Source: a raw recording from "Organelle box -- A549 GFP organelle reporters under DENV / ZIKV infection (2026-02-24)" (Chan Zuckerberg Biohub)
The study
Live A549 human lung adenocarcinoma cells, each well carrying one GFP-tagged organelle marker, were imaged in 3D every 6 h on a spinning-disk confocal: two uninfected wells, one with Dengue virus and one with Zika virus per marker. With this marker there are 9 Zika, 9 Dengue and 17 uninfected fields.

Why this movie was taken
It is one Zika field (well D2) of that collection, made to follow organelles and cell shape under infection; nobody chose it for what it shows. Left: GFP-tagged TOMM70, marking the mitochondrial outer membrane, as a maximum projection that may not span the cells' whole depth (gamma 0.7, fixed contrast; the brightest parts can saturate). Right: label-free phase of the same field, one plane. Four frames at 0, 6, 12 and 18 h after the first; filming began a few hours after virus was added, exact delay and dose not given. 0.352 µm per pixel. No channel reports which cells are infected. Cells can move, divide or detach unseen between frames; bleaching, drift and focus are uncorrected. Fields of one well may overlap and are not independent replicates.

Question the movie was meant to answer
Do the mitochondrial signal (shape, distribution, brightness) and the cells' number and appearance in phase change over 18 h in a Zika-exposed well, and does any change differ from uninfected fields?

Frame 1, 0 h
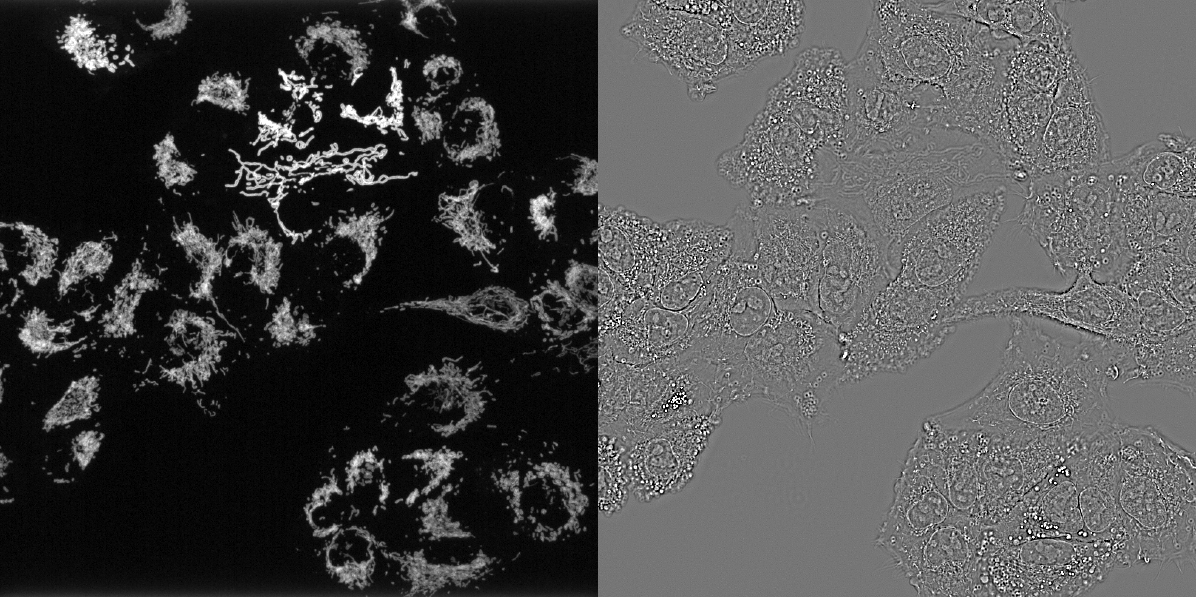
A549 cells, an epithelial-like lung adenocarcinoma line, grow here as flat islands with bare substrate between them. TOMM70-GFP marks their mitochondrial outer membrane, where TOMM70 receives chaperone-bound precursor proteins for import; in other work it also links MAVS antiviral signalling to downstream kinases. Mitochondria normally fuse, divide and travel along microtubules, so their shape reflects both metabolism and stress. Zika replicates on ER membranes, which touch mitochondria, and other studies report either elongation or fragmentation of mitochondria during infection. The experiment asks whether either appears here, or whether cells are lost.

For now the cells look viable: most are spread and attached, with distinct nuclei and nucleoli in phase, and many hold refractile granules, probably lipid droplets or vesicles. Most cells gather short, intertwined tubules around or beside the nucleus, with scattered small pieces outward. One spindle-shaped cell aligns its mitochondria along its long axis into a tapering process.

Cells already differ: a broad, thin cell carries long, sparse, very bright tubules, and bright clumped mitochondria lie beside it. Higher reporter expression is a likely reason for the brightness, though saturation may thicken these tubules. Nothing identifies infected cells, and virus was added hours earlier, so this is a starting reference rather than an uninfected baseline.

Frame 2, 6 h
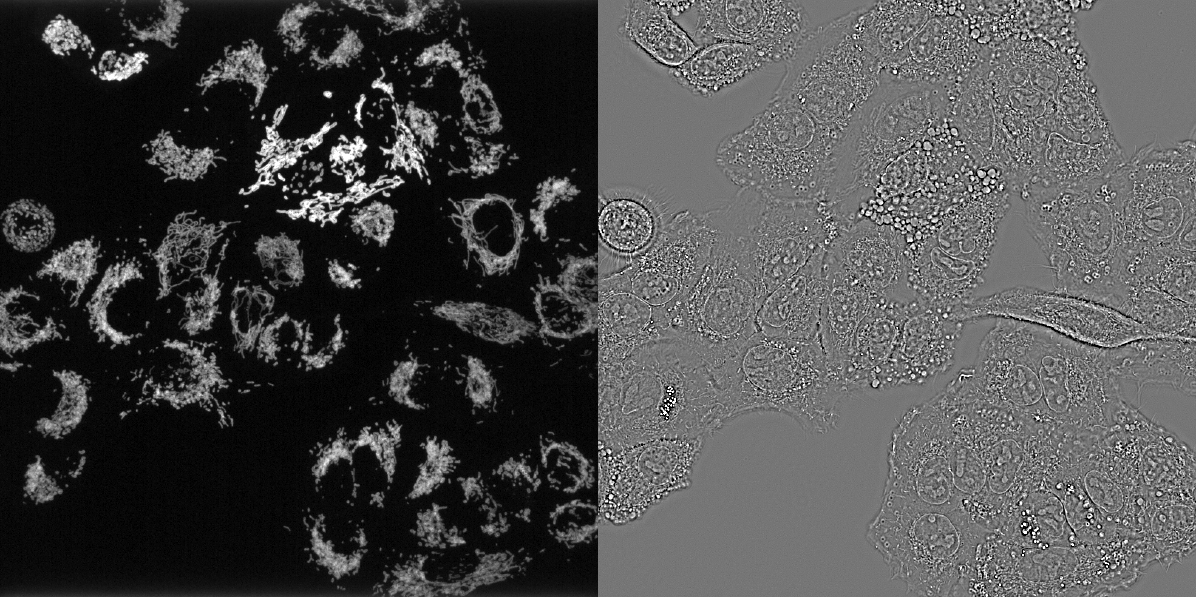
The population is still proliferating rather than being lost, and cell cover rises from about 71% to 77% of the field. A cell at the island's left edge has rounded up to about 19 µm, ringed by retraction fibres, with its mitochondria scattered as short pieces; this is most likely mitosis, when cells normally fragment mitochondria to share them out. Below the spindle cell, one nucleus with one mitochondrial mass has become two neighbouring nuclei, each with its own cluster, and the bright upper-left cell is now probably a bright pair. Both suggest divisions between frames.

Mitochondrial shape has diverged without a shared direction. Some cells hold long, thin networks caging the nucleus, others dense crescents on one side. The brightest group no longer has its single broad sheet of tubules: shorter parallel bundles remain, with compact clumps between them, though cell movement could contribute.

Within that group, a cell with its own oval nucleus is packed with large refractile vesicles, and very bright mitochondria lie in or over it; vesicles also crowd a cell along the top of the field. Zika can cause vacuolation in other epithelial cells, but lipid droplets or unrelated stress would fit too, and granular cells were already present at 0 h.

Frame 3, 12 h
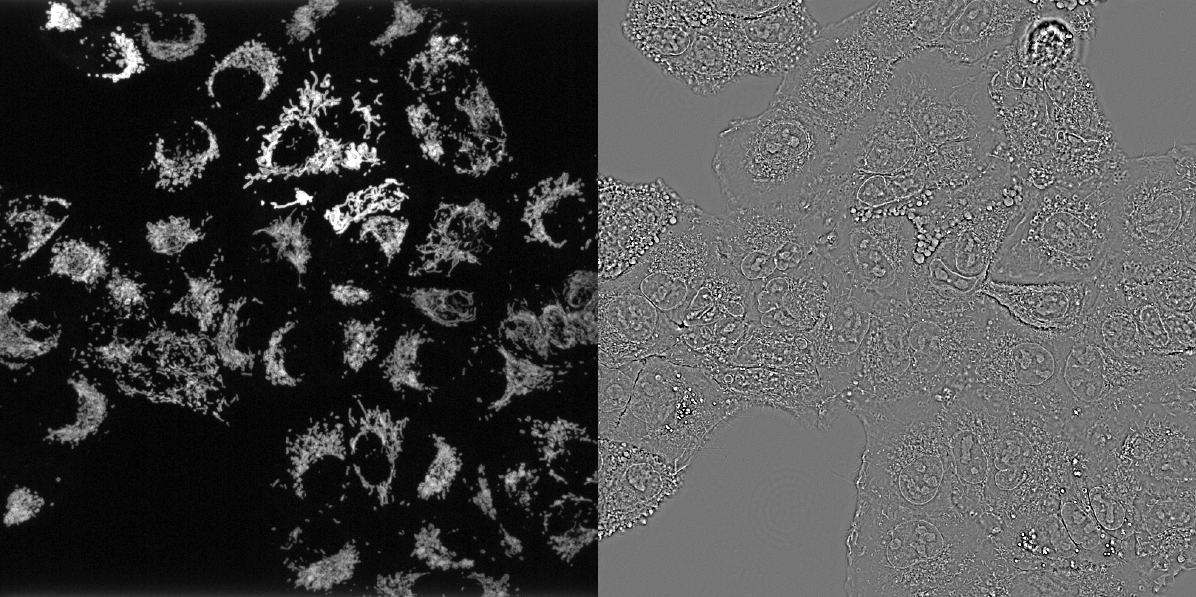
The islands are spreading into one another and mostly holding together, so the population shows no broad cytopathic loss; cover reaches about 80%. Cells have closed much of the gap between the central and lower islands, probably through migration, spreading and division. The spindle cell has drawn in its long body, and its mitochondria now curve around a shorter one. The rounded cell at the left edge is gone, but what stands there is thick and studded with refractile vesicles rather than spread, so completed mitosis is not shown. A new rounded, dark-edged cell at the top, where vesicles were dense at 6 h, holds coarse granules and patchy mitochondria. It looks more like an injured cell than the evenly textured rounded cell of 6 h, but division is not excluded.

Mitochondria are still remodelling cell by cell. The brightest tubules again form a branched network around a nucleus-sized gap, the neat nuclear cage nearby has opened into an irregular mesh, and the left-central group now spreads its mitochondria as a mesh some 40 µm across. Other cells hold crescents or short pieces. That mixture argues against uniform fragmentation or elongation.

The vesicle-packed area has thinned: vesicles now line its margins, on either side of a very bright, still tubular network. The cell may have been squeezed, shrunk or partly lost, so steadily expanding vacuolation is not supported here, and no change can be assigned to Zika.

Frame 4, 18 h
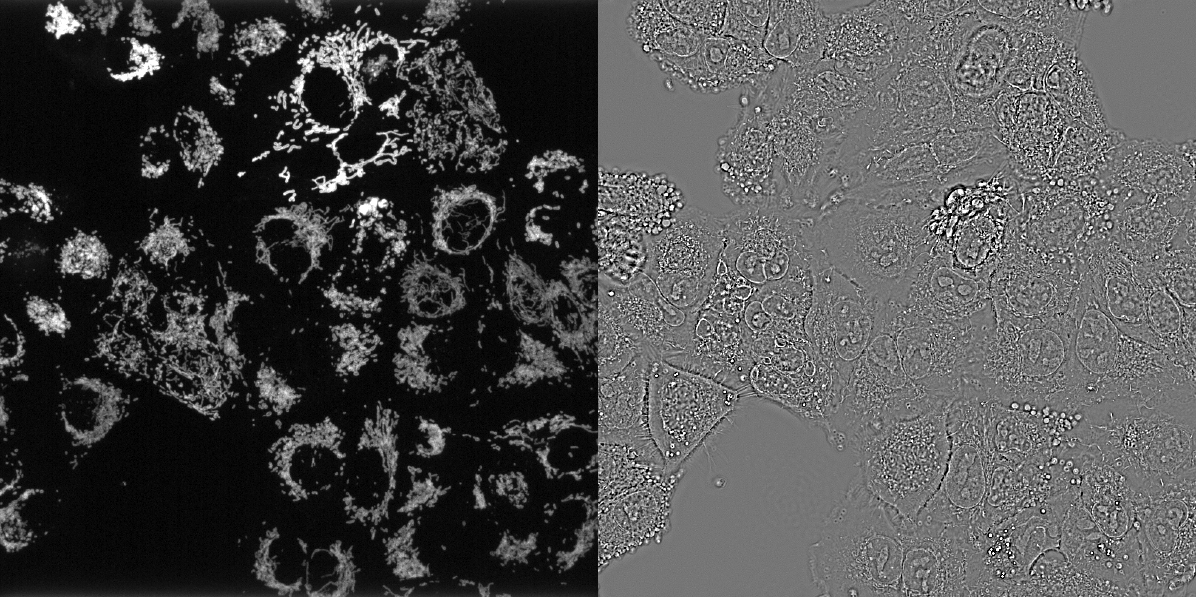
By 18 h the population is still attached and largely spread, with cover near 83%, but a few cells now look stressed. At the site of the vesicle clusters, a contracted, dark-edged cell stands packed with refractile vesicles. The mitochondria there form very bright, rounded clumps with short fragments around the nucleus, where tubules lay at 12 h. This suggests local injury or early death, though rounding also stacks mitochondria in projection. The earlier vesicle-packed cell may therefore have persisted and contracted. At the left edge, the vesicle-studded mass has resolved into a bubbly mound with a bright mitochondrial crescent and, below it, a rounded granular body with almost no TOMM70 signal, either lost or above the imaged depth. Another cell, at the edge of the bare area, has pulled into a triangle with retraction fibres.

The rounded cell at the top is gone from its place. About 25 µm away lies an oval, granular, dark-rimmed body with faint TOMM70 inside, and a neighbour's very bright tubules curve around it. It may be that cell, dying and lying on or engulfed by its neighbour, but no intermediate frame links them.

Elsewhere remodelling looks reversible: the mesh that opened at 12 h again cages its nucleus, and the former spindle cell has flattened, its mitochondria now a rounded basket. The brightest mitochondria remain long and branched.

Thus injury is cell-specific, with no common mitochondrial response; attributing it to Zika needs infection labels and the uninfected fields.

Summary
A549 cells keep their mitochondria near the nucleus by balancing microtubule transport, fusion and fission, and they redistribute them when they move, divide or become injured. At 0 h, flat islands held mostly perinuclear tubules, with long, very bright tubules in one thin cell. By 6 h, a rounded cell with scattered mitochondria and newly paired nuclei suggested division. By 12 h, the islands had spread into one another and closed much of the gap between them. The spindle-shaped cell had shortened, and mitochondria elsewhere formed cages, crescents or open meshes.

At 18 h most cells remained spread and attached, and one opened mesh again surrounded its nucleus. A contracted, vesicle-packed cell had very bright, rounded mitochondrial clumps where tubules lay at 12 h, probably a sign of local injury. Near the top, a coarse-grained cell that had rounded by 12 h was gone, and an oval body with faint TOMM70 lay nearby, ringed by a neighbour's mitochondria. Another cell, at the edge of the bare area, had pulled into a triangle with retraction fibres, yet its mitochondria still ringed a nucleus-sized gap; it could be stressed or preparing to divide. The population therefore kept growing and remodelling alongside isolated abnormal cells. Cell identities are inferred across 6 h gaps.

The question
The movie answers the question partly. Mitochondrial shape and distribution change in individual cells across all four frames, without uniform fragmentation, elongation or perinuclear collapse. Connected tubule length falls about 11% on average, but also 7–15% in four uninfected fields, so this is no sign of infection. TOMM70 brightness differs strongly between cells; its median within mitochondria falls about 10% (1–10% in the uninfected fields), and the total per covered area stays flat. Cell cover rises from 71 to 77, 80 and 83%, fastest in the first 6 h, and likely divisions support growth, though cells were not counted. Growth filled 39% of the bare area, against 56–71% in the uninfected fields and 66% in another Zika field of this well; with the two Zika fields disagreeing, the slower filling here cannot be assigned to virus. Phase shows no widespread loss. Vesicle-packed cells and a dark-edged rounded cell also occur in uninfected fields, so their presence alone does not indicate infection; their frequency was not compared. Infected cells are unmarked, and later effects could be missed: in other work, wild-type A549 cells kept their confluency through six days of low-dose Zika infection (PMC7349056).

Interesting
1. Mitochondria form broad, dispersed meshes in the left-central group at 12 and 18 h, and in the upper-right island, most clearly at 18 h. In the left-central group, phase shows closely packed, rounded outlines at both times, several containing nucleoli, so at least some are nuclei. The group could be multinucleated or overlapping cells, with vacuoles among them. Confidence is moderate for dispersal, low for cause. Membrane, DNA, ER and viral-antigen staining would distinguish them.

2. Very bright TOMM70-GFP persists in neighbouring cells, including the upper-left pair seen from 6 h, suggesting inherited high expression; equally bright cells occur in an uninfected field. Confidence is moderate for persistence, low for lineage. Frequent imaging with lineage tracking would test it; sorting cells by GFP level would show whether expression itself alters mitochondrial shape.

3. Refractile vesicles recur within the bright group before a contracted cell with rounded mitochondria appears there at 18 h, and they were dense at the top before a cell rounded there. This could be lipid overload, vacuolation or early death. Confidence is moderate for local injury, low for one continuous cell or a viral cause. Lipid, lysosome, ER, membrane-potential and caspase probes with viral antigen would help, with vesicle-rich cells counted against uninfected wells.

